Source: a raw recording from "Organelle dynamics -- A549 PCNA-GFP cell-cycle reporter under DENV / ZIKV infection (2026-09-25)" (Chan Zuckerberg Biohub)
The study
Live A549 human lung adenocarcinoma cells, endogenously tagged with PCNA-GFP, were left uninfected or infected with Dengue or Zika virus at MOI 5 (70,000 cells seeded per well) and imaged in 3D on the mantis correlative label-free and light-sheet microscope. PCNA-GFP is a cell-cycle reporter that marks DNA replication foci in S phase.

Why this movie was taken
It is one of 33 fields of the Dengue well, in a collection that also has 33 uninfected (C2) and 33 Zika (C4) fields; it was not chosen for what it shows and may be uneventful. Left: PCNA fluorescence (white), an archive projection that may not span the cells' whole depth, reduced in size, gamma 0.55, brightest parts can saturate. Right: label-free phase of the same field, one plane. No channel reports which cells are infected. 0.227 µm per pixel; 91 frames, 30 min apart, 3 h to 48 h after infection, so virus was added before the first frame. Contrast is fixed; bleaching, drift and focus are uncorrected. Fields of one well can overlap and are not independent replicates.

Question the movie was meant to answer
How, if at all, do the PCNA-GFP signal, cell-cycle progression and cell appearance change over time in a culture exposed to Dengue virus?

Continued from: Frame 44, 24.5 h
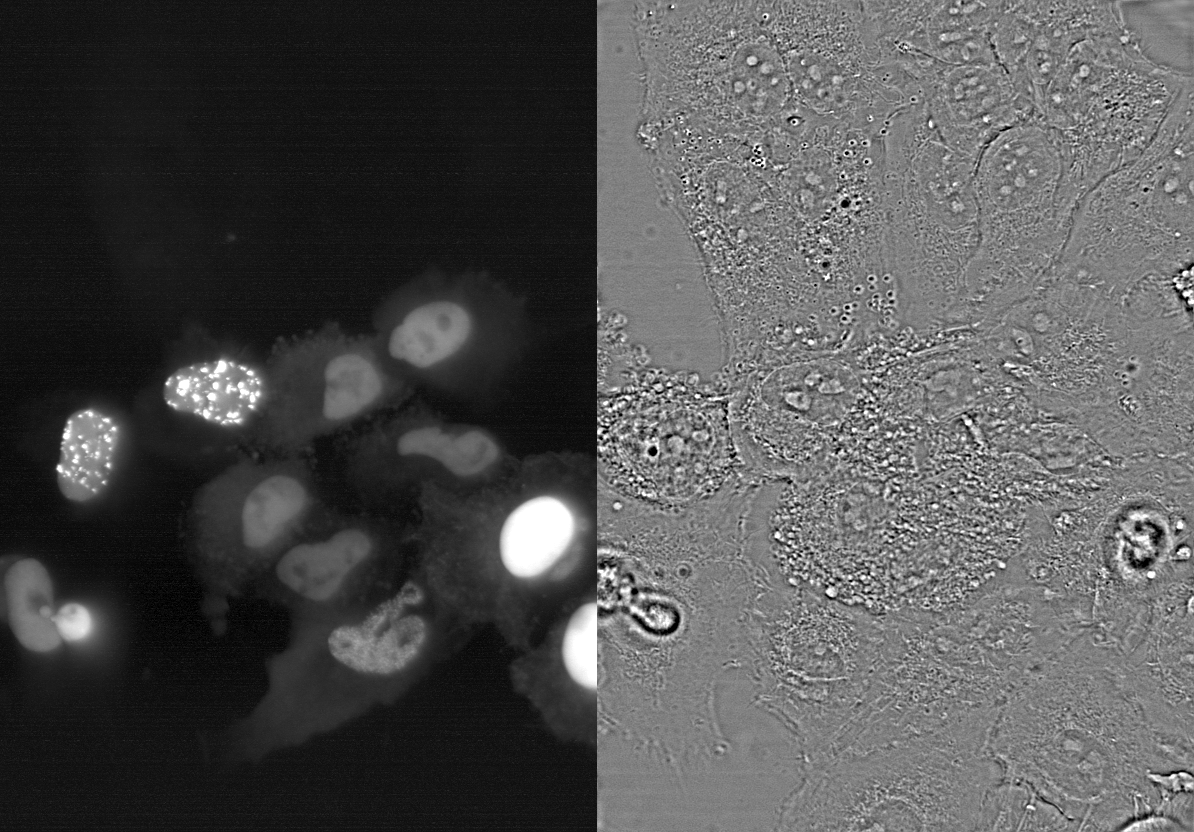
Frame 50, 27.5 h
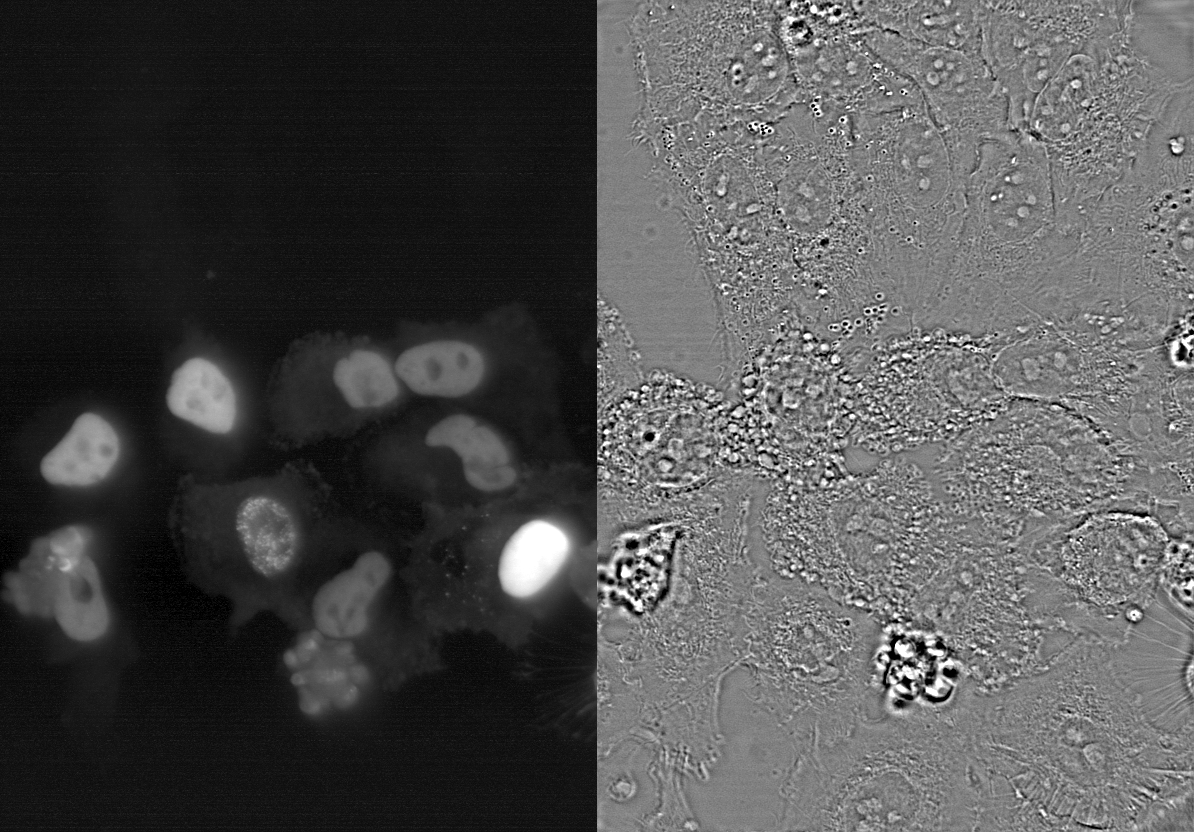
The two first-division daughters finish bulk replication almost together. Their large late-S foci give way by 25.0 h to smooth PCNA with a few tiny spots, soon lost, as clamps unload on entering G2. With S phases of roughly 16 and 14 hours, they were slow but not blocked, and 2.5 h in G2 is still unremarkable. The upper cell becomes covered in blebs again from 26.5 h, while its nucleus stays intact.

A third cell dies, the second in S phase. The lobed nucleus still has fine foci at 25.5 h, but by 26.0 h its cell has shrunk into a blebbed cluster holding several PCNA-rich bodies, fitting apoptosis; its earlier narrow extension may have reflected stress. Both daughters of the lowest cell have now died, one in apparent G1 and this one about nine hours into S. The older S-phase corpse loses its bright sphere and disperses.

One of the broad slow cell's daughters gains fine foci at 27.5 h, probably entering S about 6.5 h after birth. At the right, the second very bright cell rounds up at 27.0 h with PCNA released throughout, and retraction fibres mark its place at 27.5 h, fitting mitosis. Death and cycling thus coexist, with infection status unknown.

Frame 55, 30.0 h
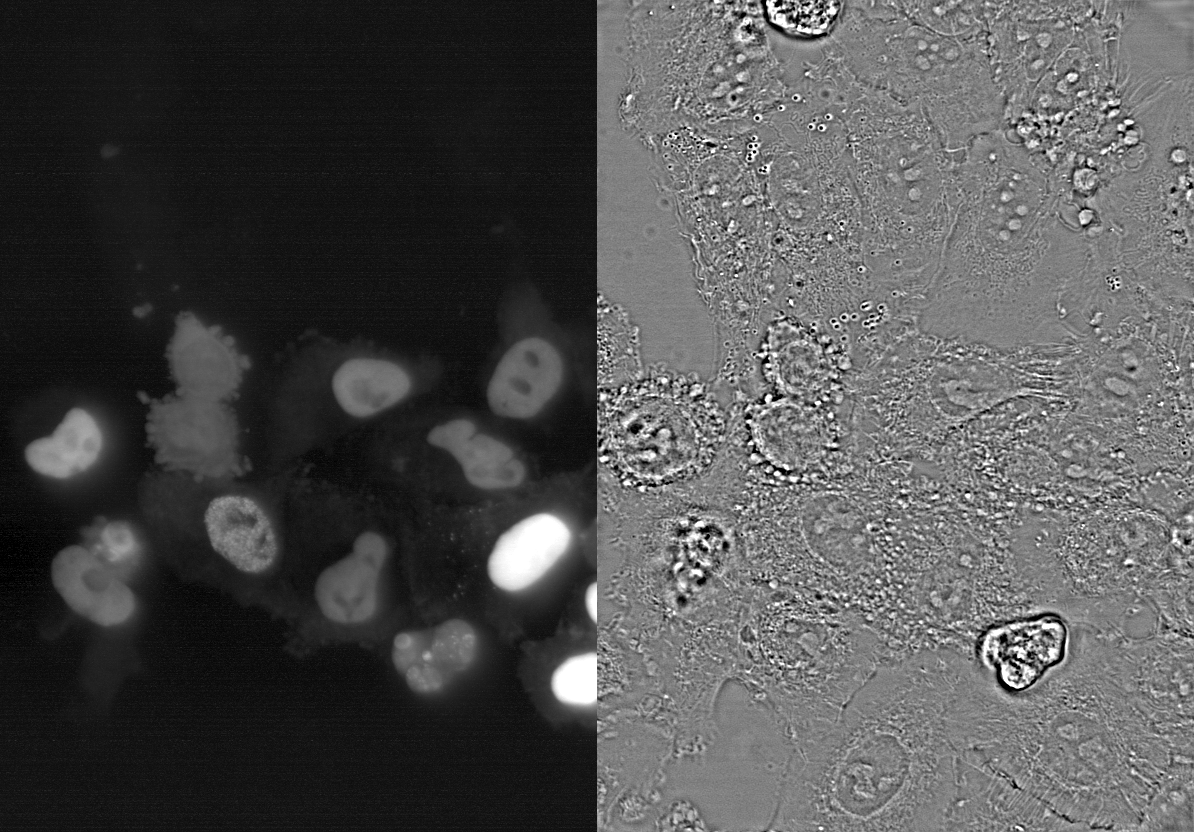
The upper first-division daughter completes its cycle despite recurrent blebbing. Its blebs withdraw by 28.5 h, it rounds up with PCNA released throughout by 29.0 h, and it has divided by 29.5 h, about 25.5 hours after its own birth and after roughly four hours in G2. Both new daughters bleb by 30.0 h, with PCNA still cell-wide, so import has barely begun. Its sister remains smooth and blebbed, a G2 now of about five hours.

The second very bright cell has also divided: by 28.0 h a re-spreading cell with intensely nuclear PCNA lies where it rounded up, and by 29.0 h another bright nucleus appears at the field edge. Its import took an hour or less, unlike that of the blebbed newborns.

The broad slow cell's replicating daughter goes from uneven clusters to denser, finer foci as its nucleus enlarges, confirming S-phase entry.

The third corpse loses its blebs, rounding into a smooth-edged body with ring-like PCNA inclusions, and detaches from its neighbours, fitting late apoptosis. Two nearly GFP-negative cells may also be dying: one becomes a compact, granular mass from 28.0 h, the other a cluster of blebs by 30.0 h.

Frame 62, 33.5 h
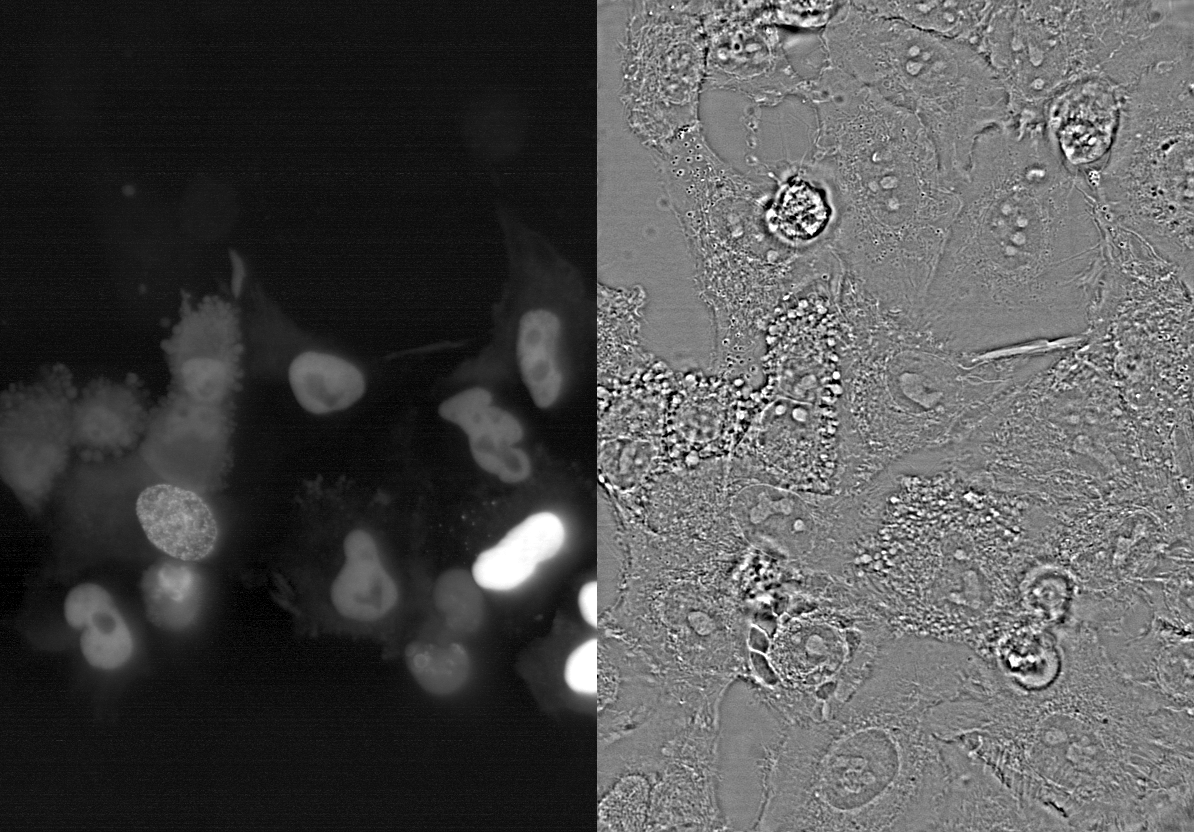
The lower first-division daughter completes its cycle. It rounds up by 30.5 h with PCNA released throughout, splits by 31.0 h and leaves two blebbed daughters. Its G2 lasted about 5.5 hours, the longest measured here, but did not become a block.

Its nieces, the upper cell's daughters, are slow to rebuild nuclear PCNA. Four hours after division most signal is still cell-wide, with only about a 2.5-fold nuclear excess in the upper one. Open-edge daughters had nearly sixfold within half an hour, and even the slower early pairs had more than threefold by about 2.5 hours. Impaired import is possible, though overlying cytoplasm in these thick, blebbed cells would also lower the contrast.

The broad slow cell's replicating daughter keeps dense fine foci after six hours, fitting early S.

Death continues among nearly GFP-negative cells. The blebbed cluster contracts and then becomes smooth-edged, supporting apoptosis; another sheet cell collapses into blebs by 31.5 h. Yet a neighbour rounds up at 32.0 h and has probably divided by 32.5 h. The third corpse separates into two rounded bodies. Infection cannot be assigned to either outcome.

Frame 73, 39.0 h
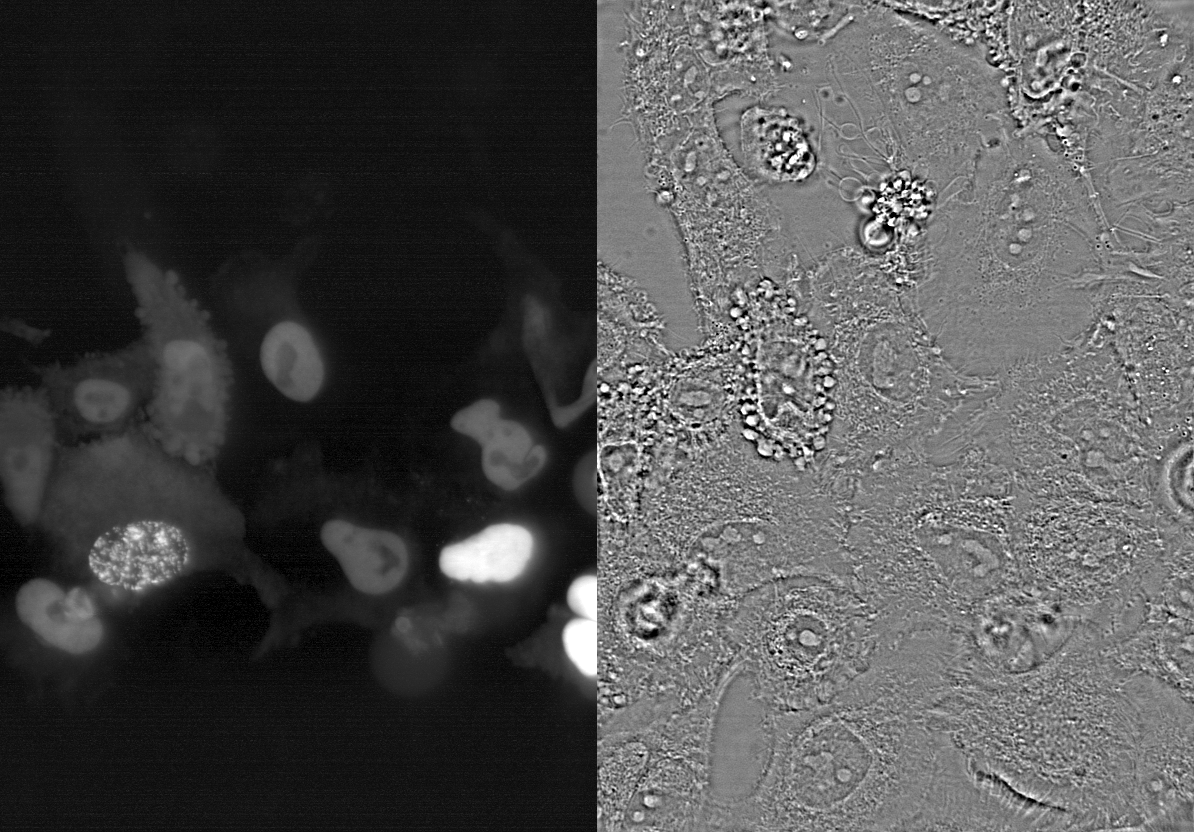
The broad slow cell's replicating daughter runs through most of its remaining S phase. Its dense fine foci gain a PCNA-rich rim by about 36.0–37.0 h, then coarsen into bright, separated clusters by 39.0 h, the late-S pattern. With foci for about 11.5 hours, it is not stalled.

Nuclear import also recovers, at least in part. One of the lower first-division cell's daughters flattens and by 36.0 h shows PCNA clearly concentrated around a dark nucleolus. Their cousins stay heavily blebbed with only a modest nuclear excess nearly ten hours after division, so import there is delayed or masked by thick cytoplasm.

The migratory open-edge daughter runs into trouble. At 34.5 h a bright bud appears at one end of its elongated nucleus; by 35.5 h the bud has swollen into a rounded body with a dark, nucleolus-like area while the main nucleus dims, and by 36.5 h the nuclear outline is hazy. Squeezing through a constriction, with herniation or PCNA leakage, would fit; intact passage is not shown.

Another nearly GFP-negative cell collapses into blebs by 37.0 h, leaving a gap in the sheet. Several smooth nuclei neither replicate nor divide: three of the slow cells' four daughters, about 17 hours after birth, and the second-division sister, after more than 33. Prolonged G1 or arrest fits, but Dengue cannot be blamed.

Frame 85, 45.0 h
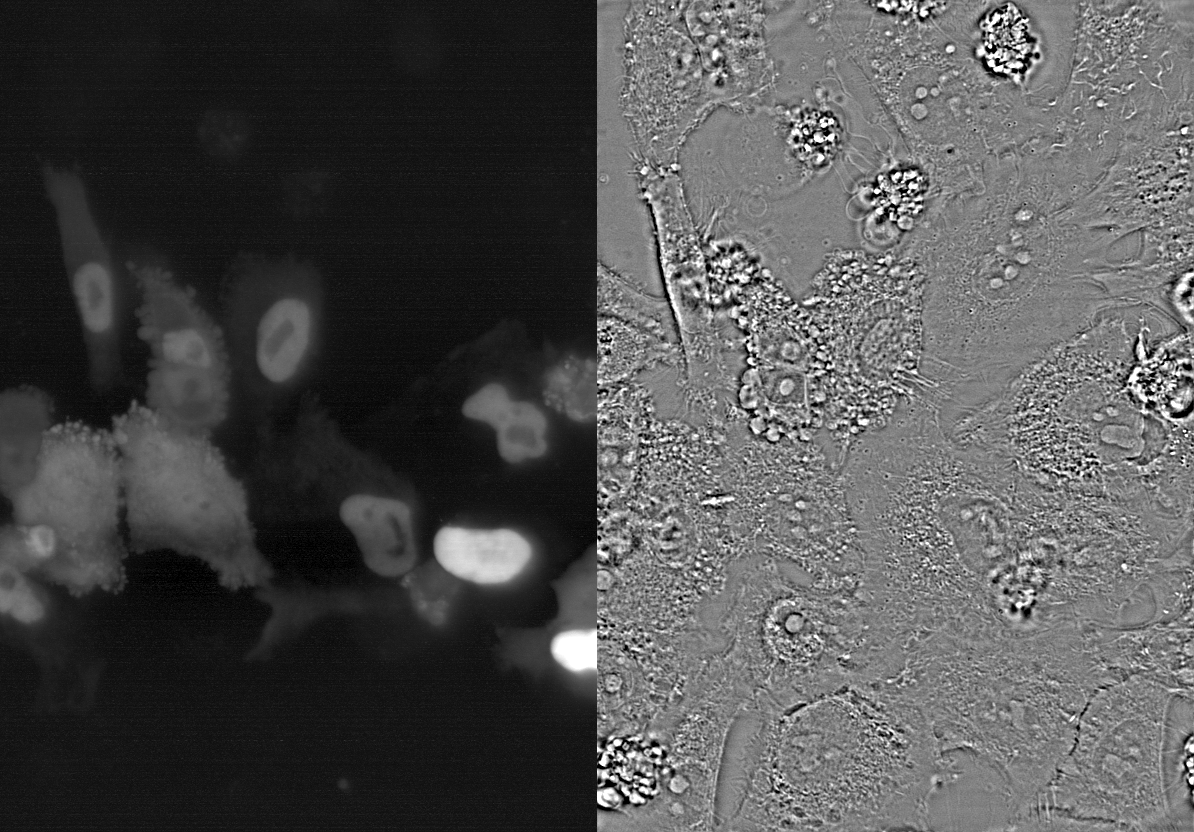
The broad slow cell's replicating daughter finishes S phase and divides. Only a few foci remain on smooth PCNA by 40.0 h and they are gone by 41.0 h, giving an S phase of about 12.5 hours. After roughly three hours in G2 its nucleus turns coarsely mottled at 43.0 h, fitting chromatin condensation; at 43.5 h the rounded cell shows a dark metaphase plate, and by 44.0 h it has split, 23 hours after its birth. A full cycle is therefore still possible this late. Its daughters re-spread by 45.0 h with PCNA still cell-wide and no clear nuclear excess, again slower than the open-edge daughters.

The upper first-division cell's progeny remain blebbed with weak nuclear excess about 15 hours after division. By contrast, their cousin with restored import elongates and migrates to the free margin, without foci.

Deaths accumulate. The open-edge daughter whose nucleus had budded contracts and collapses into blebs at 43.5 h, about 30 hours after birth and without ever replicating. At least two nearly GFP-negative cells become granular clusters from 43.0 h. That would suit late Dengue cytopathology, but crowding, imaging stress or ordinary turnover remain possible, and infection is unmarked.

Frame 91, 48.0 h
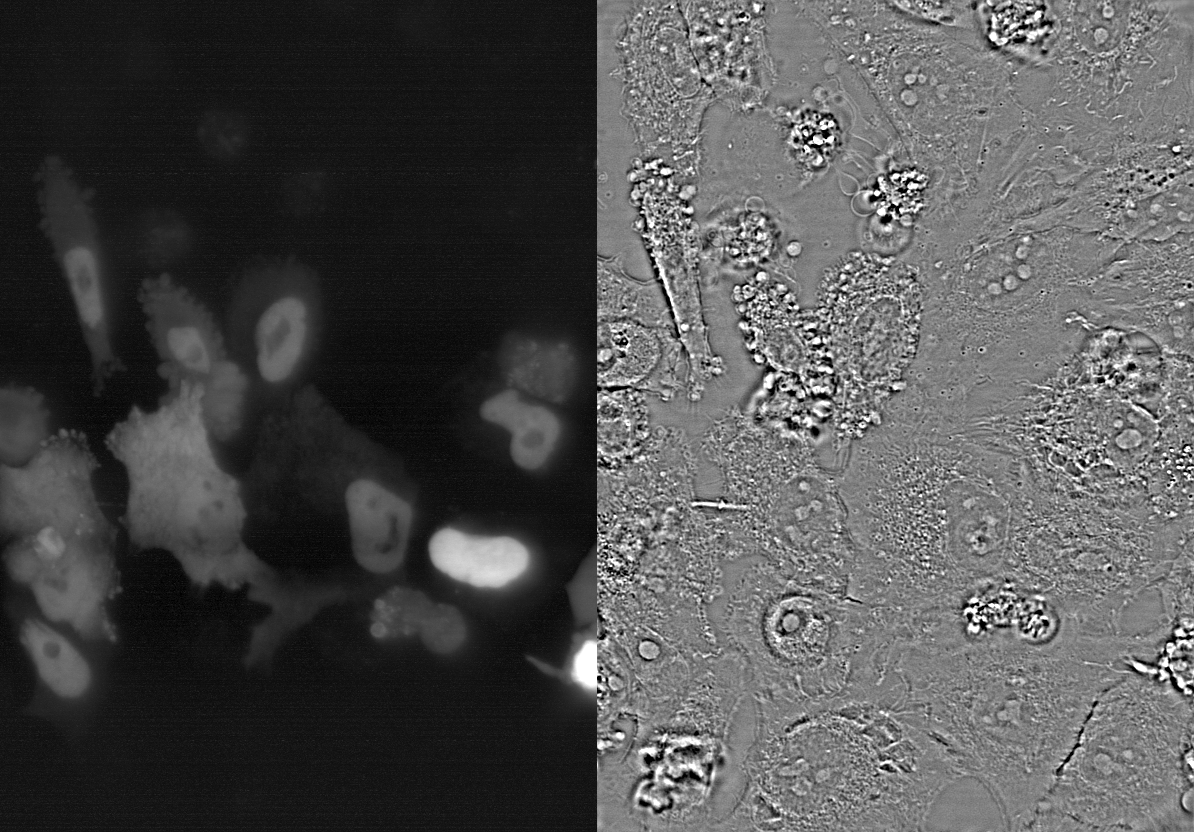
One of the blebbed cells born from the upper first-division cell contracts at 46.5–47.0 h, about 17 hours after birth. Its lower body balloons into large, irregular lobes that remain clumped at 48.0 h. This probably begins death, but earlier blebbing reversed here, so one hour is too short to decide. Its sister keeps an intact, smooth nucleus. The elongated cousin at the free margin also shortens and blebs at 46.0 h, then re-extends by 46.5 h.

The latest daughters still hold mostly cell-wide PCNA four hours after division. The one nearer these cells is well spread, with nucleoli visible in phase, so thick cytoplasm explains its weak nuclear excess less well. Daughters born late in uninfected fields of this experiment can also stay cell-wide for four hours or more, so the delay need not involve Dengue.

The corpse beside the very bright nucleus rounds into two smooth bodies, fitting late apoptosis.

The second-division sister is still smooth 42.5 hours after birth, so it probably left the cycle. No readable nucleus has clear replication foci at 48 h, against five at 3 h. Reduced S-phase entry is possible, but few cells are scorable, and crowding, imaging stress, cell loss or Dengue could contribute.

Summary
PCNA clamps DNA polymerase onto its template, so GFP-PCNA gathers into foci in S phase, spreads smoothly through the nucleus in G1 and G2, and fills the cell when the nuclear envelope opens at mitosis. At 3 h this culture was cycling asynchronously, with five replicating nuclei. G2 cells divided by 4.0 and 5.5 h, and replicating cells went from fine foci to large late-S clusters, smooth G2 and mitosis (for example, division by 10.5 h). Newborn cells entered S from 8.5 h. Three S phases followed from start to finish lasted about 12.5–16 h, and G2 ranged from about 2.5 to 5.5 h. One bright cell shifted PCNA from a reticular perinuclear zone into its nucleus from about 13 h. Apoptosis-like deaths began at 18 h, in a G1-like cell, and then struck two S-phase cells at 20 and 26 h; both daughters of one cell died. Deaths continued to accumulate, including among nearly GFP-negative cells and, at 43.5 h, in a cell that had not replicated for 30 h. Division also continued, the last by 44 h. By 48 h the surviving readable nuclei were smooth, many cells blebbed, and gaps had opened in the sheet.

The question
The movie answers it partly: it describes the changes but cannot attribute them to Dengue. Cells replicate and divide throughout the first day (3.0, 10.5 and 17.5 h), and one lineage completes a whole cycle by 44 h, so there is no block common to all cells. Later, blebbing and death increase (27.5 and 48.0 h) and clear foci fall from five nuclei at 3 h to none at 48 h. Three uninfected fields compared over the same period stayed nearly free of corpses while their sheets filled in, and two still had replicating nuclei at 48 h; two other Dengue fields collected many corpses and showed no foci at 48 h. Accumulating death therefore goes with the Dengue well. This is one well per condition, with few GFP-positive cells and no infection marker, so well effects and imaging stress remain possible. Infection staining and more wells are needed.

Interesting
1. Some daughters regain nuclear PCNA slowly. Open-edge daughters took half an hour after 13.0 h, the earliest pairs a few hours, and those born by 44 h remained mostly cell-wide at 48 h. Dengue depletes several nucleoporins by 24–48 h (PMC7354628), but late-born uninfected daughters showed similar delays, so crowding, cell shape or the tag may explain it. Confidence is moderate for the delay, very low for a viral cause. Test with an NLS reporter, full-depth imaging, and nucleoporin and viral-antigen staining.

2. Heavy blebbing was often reversible. The first-division daughters blebbed repeatedly yet replicated and divided by 29.5 and 31.0 h, suggesting cortical hypercontractility rather than commitment to death. Newborn cells in uninfected fields also bleb but mostly smooth within hours. Confidence is high for survival, low for mechanism. Test with ROCK inhibition and a caspase reporter.

3. Sisters differed in G1 length: one second-division daughter entered S at about six hours, while the other stayed smooth to 48 h, 42.5 hours after birth. Of the slow cells' four daughters only one replicated; the other three stayed smooth for more than 25 hours. In other cells, DNA damage inherited from the mother's S phase raises p21 and holds daughters in G1 (PMC5364389), and A549 cells with p21 enter such prolonged G0/G1-like states (PMC11876327). Confidence is moderate; test with p21 and CDK2 reporters across many sister pairs in all wells.

